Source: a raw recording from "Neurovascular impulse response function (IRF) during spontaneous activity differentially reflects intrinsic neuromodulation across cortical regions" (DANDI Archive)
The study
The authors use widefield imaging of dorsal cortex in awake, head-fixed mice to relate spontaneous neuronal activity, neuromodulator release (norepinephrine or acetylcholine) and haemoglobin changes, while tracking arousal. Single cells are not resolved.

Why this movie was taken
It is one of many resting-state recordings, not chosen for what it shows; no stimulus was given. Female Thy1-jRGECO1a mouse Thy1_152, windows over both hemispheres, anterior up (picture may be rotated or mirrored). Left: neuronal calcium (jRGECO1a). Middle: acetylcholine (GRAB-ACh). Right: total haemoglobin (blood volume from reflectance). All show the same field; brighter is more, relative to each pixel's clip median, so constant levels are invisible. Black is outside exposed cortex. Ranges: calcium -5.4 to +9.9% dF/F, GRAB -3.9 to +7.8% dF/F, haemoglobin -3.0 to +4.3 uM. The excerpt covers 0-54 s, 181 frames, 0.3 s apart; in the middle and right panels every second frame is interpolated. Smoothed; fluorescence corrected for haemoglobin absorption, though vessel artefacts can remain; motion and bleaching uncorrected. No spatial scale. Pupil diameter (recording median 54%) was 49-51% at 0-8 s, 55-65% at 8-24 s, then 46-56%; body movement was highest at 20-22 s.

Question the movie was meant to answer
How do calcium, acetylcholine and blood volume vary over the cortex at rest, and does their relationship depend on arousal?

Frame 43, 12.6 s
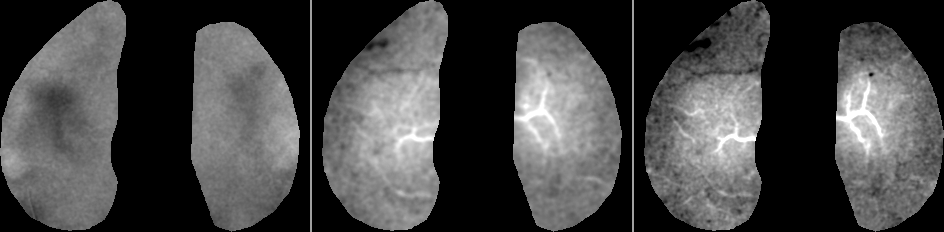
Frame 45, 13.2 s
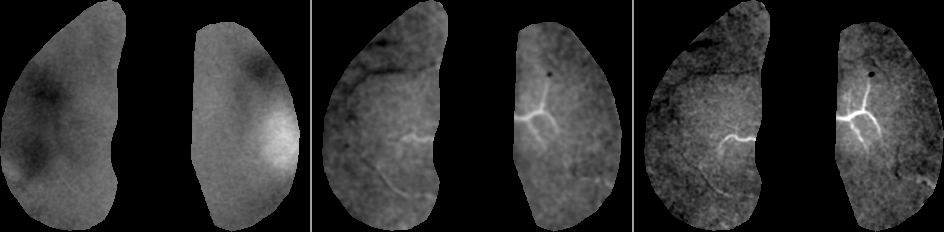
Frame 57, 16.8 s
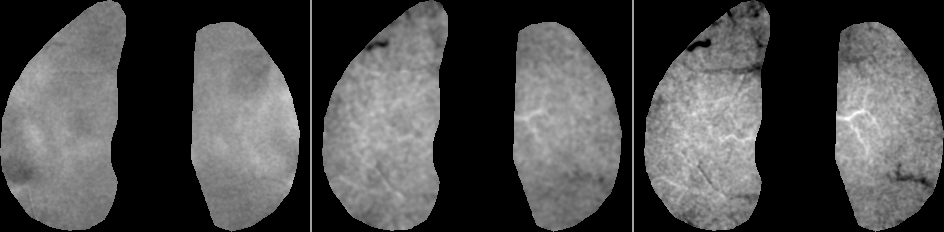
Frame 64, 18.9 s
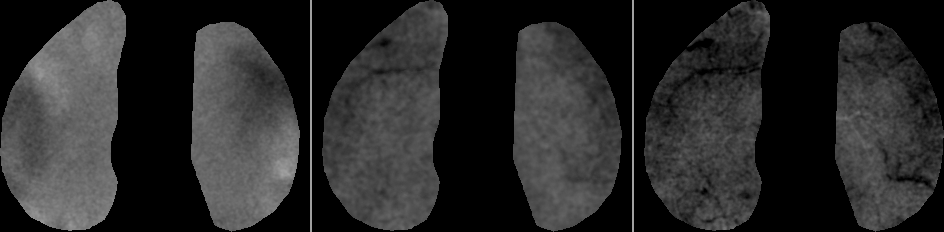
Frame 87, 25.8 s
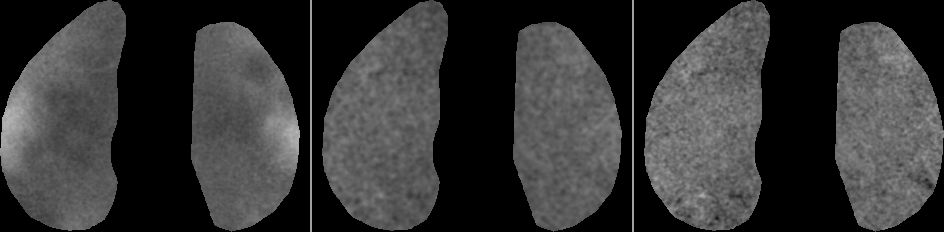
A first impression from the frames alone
Medial bursts are repeatedly followed by lateral foci within about a second. Seen, using frames and notes: medial activity gives way to lateral foci at 17.4-17.7 to 18.3, 23.7 to 24.6, 25.2 to 25.8, 32.1-32.4 to 32.7, 33.6 to 33.9, 35.4 to 36.0, 41.4 to 42.0, 42.9 to 43.2 and 49.5 to 50.1 s. During several bursts (7.5, 10.8, 29.1, 35.4, 40.5, 48.9 s) a lateral territory stays low or only modestly raised, so it seems to be held back and then released. The notes say 'alternation' without giving a direction. Inference: a stereotyped medial-to-lateral sequence, by propagation, disinhibition or sequential thalamic drive. Frequent bursts would make some follow-ons occur by chance.

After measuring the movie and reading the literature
Side cortex tends to light up after midline
In two resting clips from one mouse, activity at the outer edges of the cortex was higher just after than just before 28 of 44 midline bursts, a loose tendency at about 0.3-1.2 seconds that was not clear in any of four other mice and does not look like a travelling wave.

Tests that could not be run come first: behaviour exists only as 2 s means, the 10 Hz recordings were not available, and nothing was manipulated. Cause and mechanism are therefore untested.

The first reader saw midline bursts give way to foci at the outer edges of the cortex. Lateral level was higher in the 1.2 s after than before in 12 of 19 bursts here and 16 of 25 in a second recording of the same mouse, both beyond shifted burst times. In this clip 15 of 21 medial peaks had a lateral peak 0.3-1.2 s later and 10 of 21 had one before, against 9.7 by chance. The medial-lateral correlation is 0.52 at +0.6 s and 0.15 at -0.6 s, and prediction runs one way. It remains in 24-54 s, outside the large arousal-linked burst, and mostly after removing local blood volume.

Much speaks for caution. Among the nine listed events lateral activity was high after eight but also before six, and both sides rose in four. Over a third of bursts go the other way. Significance depends on filtering (p 0.004 to 0.23), the left side alone is not significant, and left-right pairs that should be symmetric reach 0.72 in this clip. In the second recording the coupling is weak, and peak-count and Granger tests are not significant. None of four other mice is significant, although all have the same sign (Fisher p 0.10); in one of them prediction ran from lateral to medial.

The pattern does not look like propagation. Cortex out to about 60% of the way to the edge moves together, then the outermost zone is late by a step. 'Held back and released' holds only in relative terms: lateral cortex is dimmer than medial during bursts but above its own baseline. I infer two partly independent bilateral patterns with a biased order. Chance (about 20%) and a behavioural sequence (about 10%) remain. Display processing should not create an order, and halving the frame rate keeps it, but short excerpts can exaggerate it.

The dataset record does not address this and the paper was not found. The nearest paper I opened describes a wave mode with a medial source in anaesthetised voltage imaging (PMC8055070); awake voltage imaging reports similar modes and more local sources (PMC10015011). What is left as new is a lateral lag near one second in awake calcium data, established at best for one mouse.

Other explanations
1. Chance follow-ons from frequent bursts plus many tests: about 20%. For: 6 of 9 listed events also have lateral activity before; p depends on filter (0.004-0.23 over); homotopic pairs that should be symmetric scatter with SD 0.28, max 0.72; 0 of 4 other mice significant. Against: 0.85 and 0.79 exceed all 10 homotopic values; both recordings pass the burst after-minus-before test.
2. Behavioural sequence (body movement, then whisking): about 10%. Untested, behaviour is only in 2 s means.
3. Smooth medial-to-lateral travelling wave: about 5%. Against: zero lag over the inner 60%, then a step. Waves faster than 0.3 s are invisible here but would not give a 0.6 s lag.
4. Haemoglobin-correction, vessel, motion or processing artefact: about 3%. HbT explains 1-9% of lateral calcium and asymmetry stays 0.46-0.88; on the right in main it falls from 0.98 to 0.64, so a part there is shared with HbT. Motion was not measured.
5. Slow shared arousal drift: about 2%. Against: present in 24-54 s and with a 1.2 s high-pass.
Disinhibition: no support in main (lateral is raised during bursts); second recording has a non-significant dip (-0.14 at -0.3 s, p 0.13). Sequential thalamic drive: untested.

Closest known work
Nearest opened: PMC8055070, anaesthetised mice, voltage imaging, 0.5-4 Hz: the second principal wave mode 'appears as a source localized medially halfway along the rostral-caudal axis', spreading mainly to rostral and caudal cortex. Same: bilateral medial origin. Differs: anaesthesia, voltage, travelling delta waves. Left as new: a 0.6-1.2 s step-like lateral lag in awake calcium data, in one mouse.
PMC10015011 (opened): awake and waking mice, voltage; modes similar across states, more local sources/sinks awake; anaesthetised global waves run fronto-lateral to parietal-medial, roughly opposite. No test of lateral foci after medial bursts in the passages read.
PMC5401891 (opened): recurring slow-wave motifs on other axes; window did not reach far lateral.
PMC6284571 (opened): commentary; different area sets coactivate at different phases of global waves. No medial-to-lateral result in the passages read.
PMC7026117, PMC8385384 (opened): limb/barrel motifs and flow portraits; no such order in the passages read.
PMC3928052 (Mohajerani 2013, 'Spontaneous cortical activity alternates between motifs defined by regional axonal projections'): not available, a lead only.

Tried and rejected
Fixed sequence: rejected (7 of 19 and 9 of 25 bursts reversed). Graded propagation: disfavoured. Active lateral suppression in main: not supported. HbT contamination as sole source: rejected. Arousal burst as sole source: rejected.
PROCESSING: pixel-median subtraction and display scaling are symmetric in time, smoothing is spatial, and interpolation affects only the other two panels (metadata), so none should create an order (inference). Halving the frame rate keeps the sign in both phases (0.26, 0.47 main; 0.24, 0.25 other). Excerpting can exaggerate it: 54 s clips with about 20 bursts, chosen by others.
CONTROLS: planted r=0.5 link at +0.6 s gives asymmetry 0.66 and 0.45, so such links are detectable; left-right pairs that should be near 0 gave up to 0.72. Lateral-triggered averages show only a weak preceding medial rise (0.32 z at -0.6 s in main, 0.22-0.24 in the other). In Thy1_207 and Thy1_211 prediction also ran lateral to medial (Granger p 0.04 and 0.002); in Thy1_207 the forward direction was equal (p 0.04).

